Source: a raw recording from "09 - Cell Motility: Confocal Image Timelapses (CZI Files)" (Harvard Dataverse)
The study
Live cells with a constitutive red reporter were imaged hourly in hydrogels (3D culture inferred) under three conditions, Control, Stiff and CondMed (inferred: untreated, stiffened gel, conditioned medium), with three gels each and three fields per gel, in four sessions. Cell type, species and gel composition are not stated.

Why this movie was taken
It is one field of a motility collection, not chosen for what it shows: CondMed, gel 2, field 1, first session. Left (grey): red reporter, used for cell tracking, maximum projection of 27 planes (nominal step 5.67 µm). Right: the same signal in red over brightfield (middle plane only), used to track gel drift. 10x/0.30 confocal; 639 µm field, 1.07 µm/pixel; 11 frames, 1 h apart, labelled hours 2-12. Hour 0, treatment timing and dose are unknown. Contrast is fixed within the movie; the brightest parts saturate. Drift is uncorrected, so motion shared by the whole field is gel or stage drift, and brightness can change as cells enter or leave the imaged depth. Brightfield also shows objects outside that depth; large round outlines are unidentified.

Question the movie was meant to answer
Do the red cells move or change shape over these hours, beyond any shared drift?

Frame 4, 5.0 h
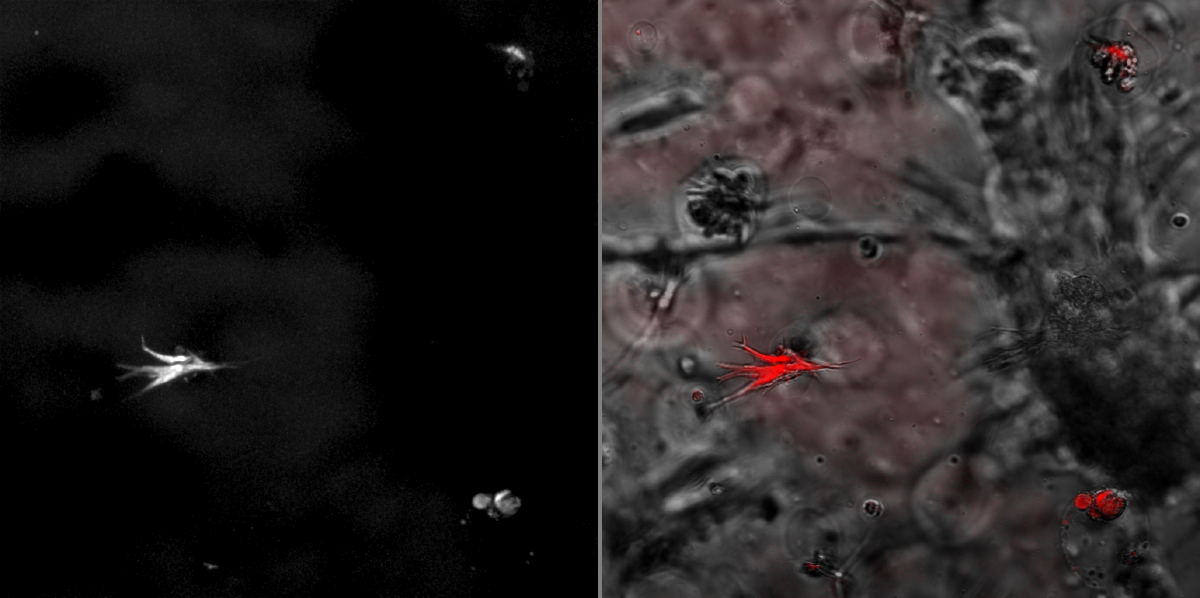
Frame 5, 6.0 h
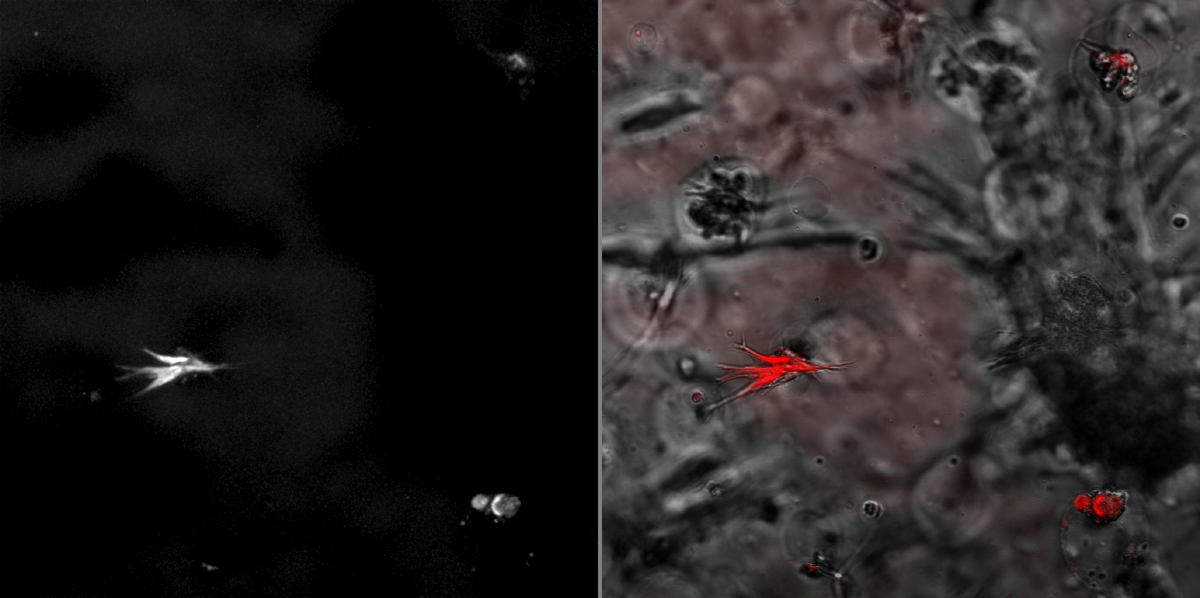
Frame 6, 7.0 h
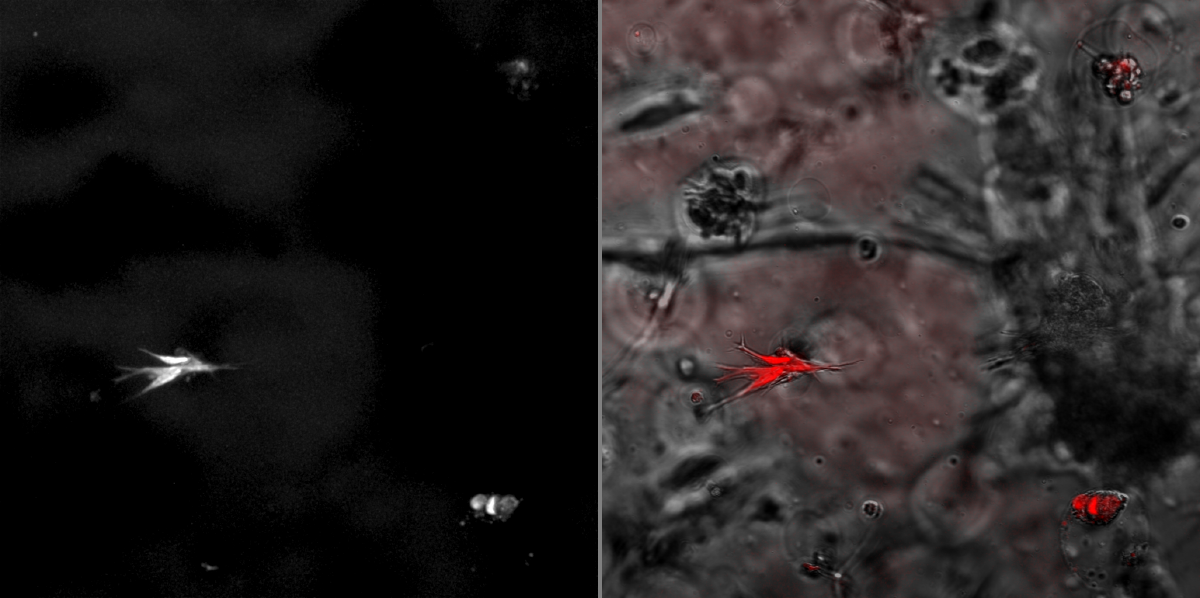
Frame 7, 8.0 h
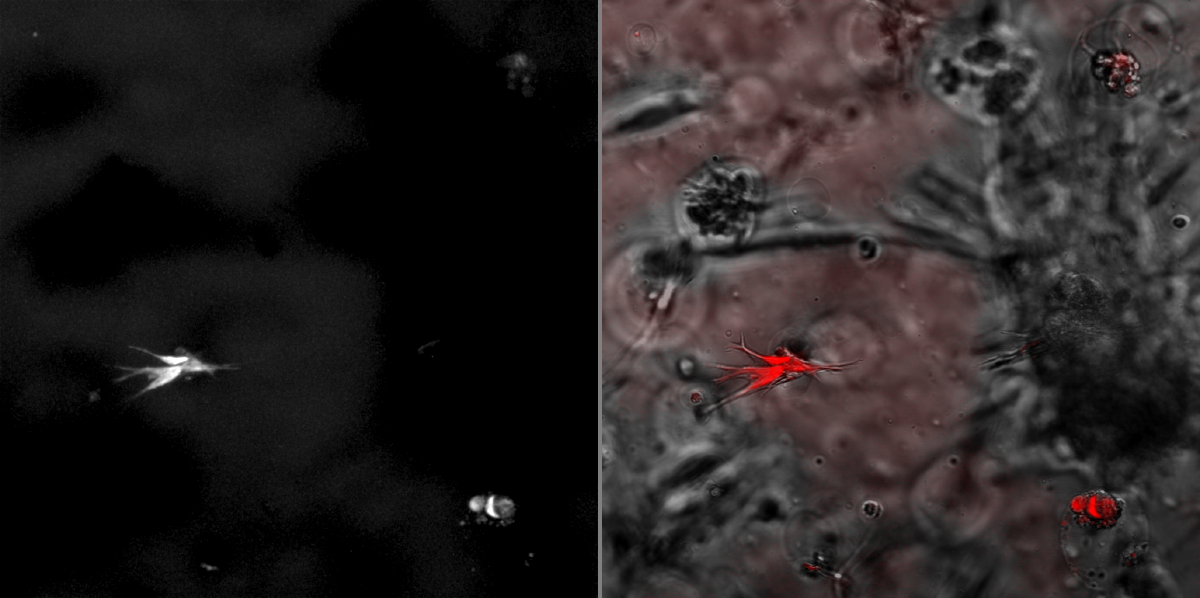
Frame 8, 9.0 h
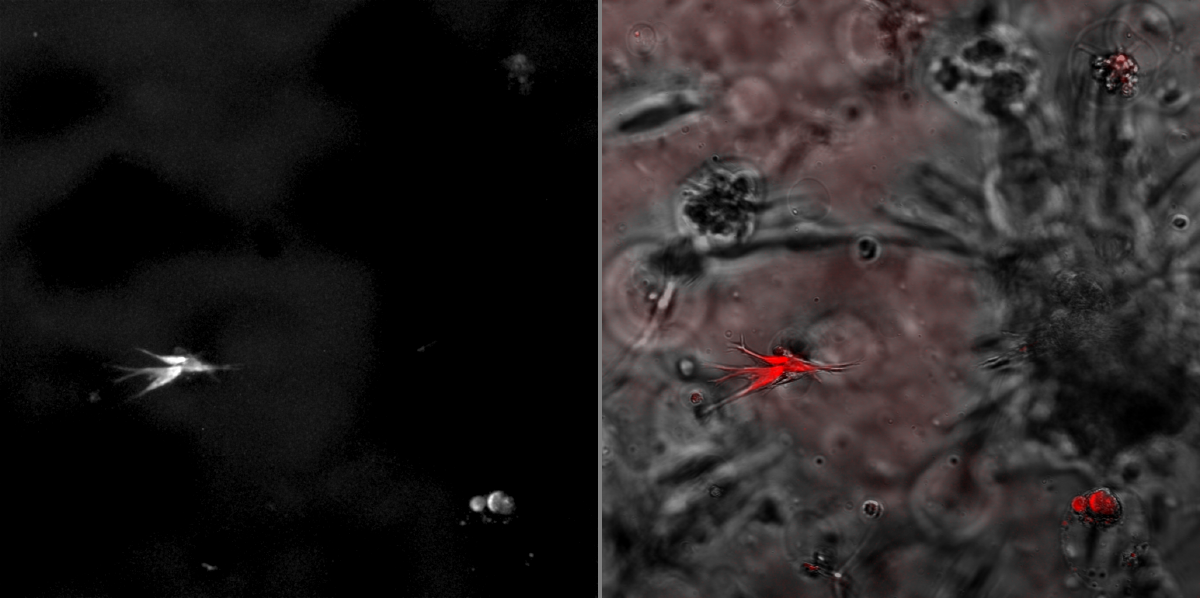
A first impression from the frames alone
A strand that may tie the left edge to the dark mass gives way at its far end soon after the mass starts to recede. Seen: the strand runs from the left edge toward the mass across more than half the field. The mass starts receding at about 6-7 h. Between 7 and 8 h the far-left segment disappears, leaving a rounded dark end that draws in slightly afterwards, while the small sphere beside the strand stays put. Inference: the mass may load the strand until its most distant, weakest attachment fails, and release of that tether could then free the mass to shift further. The earlier notes treat the two events separately. A remote tug between cells through one long cable would be notable. The order rests on hourly frames of blurred structures, so coincidence or movement in depth remains possible.

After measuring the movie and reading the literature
A cell-like body loses its tail, then shifts
In one of six hydrogel movies, a long blurred cell-like body loses its left-hand extension between two hourly frames and shifts about 10-16 µm away from that side; a large dark mass nearby was already receding and recedes faster afterwards, but a mechanical link is untested.

First, what could not be tested. The tether idea needs proof of continuity, tension, recoil and release. Continuity is doubtful: until 4 h the right part of the strand is faint or stops short of the mass, and it can be traced there only by about 7 h. Recoil was sought, but the method recovered imposed slides only partly. Tension and release need cutting or drugs. A field with strand loss but no mass, or the reverse, was not found: 0 of 5 other movies shows a matching loss.

What is seen is one event. A dark swelling with a process on each side is present from the first frame. Its left process thickens, then is gone between 7 and 8 h and stays gone. The swelling shifts about 10 px to the right from 7 to 9 h, about 16 px from its early position. Some 5 px came before the loss. One method puts the main shift in the hour of the loss and another in the next hour, so the order is open.

The mass gives mixed evidence. Its lower right edge recedes from 4-5 h, three hours before the loss; its left part hardly moves until 8-10 h. After the loss the edge is faster in 4 of 4 strips, for example 15.7 to 23.8 px/h. That favours the first reader, and corrects my earlier measure, which hid it. But the main rise is at 9-10 h, 1-2 h late, and the mass moves upwards and slightly left, towards the strand's side, where a leftward tether would not have opposed it. The strand's middle and right part moves up with it at 9-10 h, so contact or connection is possible.

Could the data make this? The fluorescence projection is irrelevant because the strand is seen in brightfield. That brightfield is a single middle plane of blurred objects, shrunk and sampled hourly: local movement in depth could remove the segment or shift the mass edge. Global drift, refocus and dark clipping are excluded.

My reading, about 60%, is ordinary tail retraction by an elongated cell beside a mass moving for its own reasons. Cell identity, tail and migration are inferred; the body stopping after 9 h is not what steady migration predicts. The nearest opened paper, PMC6863396, describes fast rear retraction in 3D matrix. The record does not mention the event. Full brightfield stacks every few minutes with a membrane label, and laser cutting, would decide.

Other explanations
(1) The left segment was another cell's process that withdrew off the field: about 15%. FOR: a separate dark piece at the left edge at 3-4 h. AGAINST: body shift at the same time, which does not exclude it.
(2) The segment left the focal depth: about 12%. FOR: single blurred plane. AGAINST: neighbours and global sharpness unchanged, absent for all 5 later frames.
(3) Tether: the mass loads the strand, the far end fails, the mass is freed: about 10%. FOR: the mass edge is faster after the loss in 4 of 4 strips; strand middle and right part shift up about 3-6 px at 9-10 h with the mass's fastest hour. AGAINST: recession on the right began about 3 h before the loss; the main rise comes 1-2 h after it; mass centroid moves mainly up and slightly left (x 523 to 503 at threshold 25, 519 to 490 at threshold 32), towards the strand, so a leftward tether would not have held it; continuity is not shown. Tension, loading and release are untested.
(4) Drift, scaling or splice artefact: under 3%.

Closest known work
Nearest opened: PMC6863396 (passages), rear retraction as a fast dynamic step of migration in 3D matrix. Same: an elongated cell's rear withdraws and the cell moves forward. Different: labelled cells in cell-derived matrix, fast imaging, mechanism tested; here one unlabelled blurred event at hourly frames. Nothing about retraction itself is left as new; only the coincidence with a faster-receding mass is left, and its cause is untested.
Not opened, opening lines only: PMC10881163, fibroblasts with irregular abrupt retractions of a narrow trailing edge; PMC7984637, 3D rear retraction models; PMC10400639, long-range cell-cell force through matrix rather than a breaking cellular cable; PMC7226329, nanotube and microtube review.

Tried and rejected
Sliding of marks along the strand: at 7-8 h tracked segments gave -2.0 to +2.1 px, with one blurred segment at +6.2; imposed slides of 3-10 px came back mostly at a quarter to four fifths of their size, so the null does not count. A first mass-edge measure in pooled columns hid the speed-up after 8 h and failed after 10 h; the strip measure of the largest connected dark region replaces it, and my earlier 'no change in speed' is withdrawn. At threshold 28 the 480-510 strip reverses at 10-11 h (+16 px), probably by merging with separate dark blobs. Texture tracking inside the mass failed (low correlation).

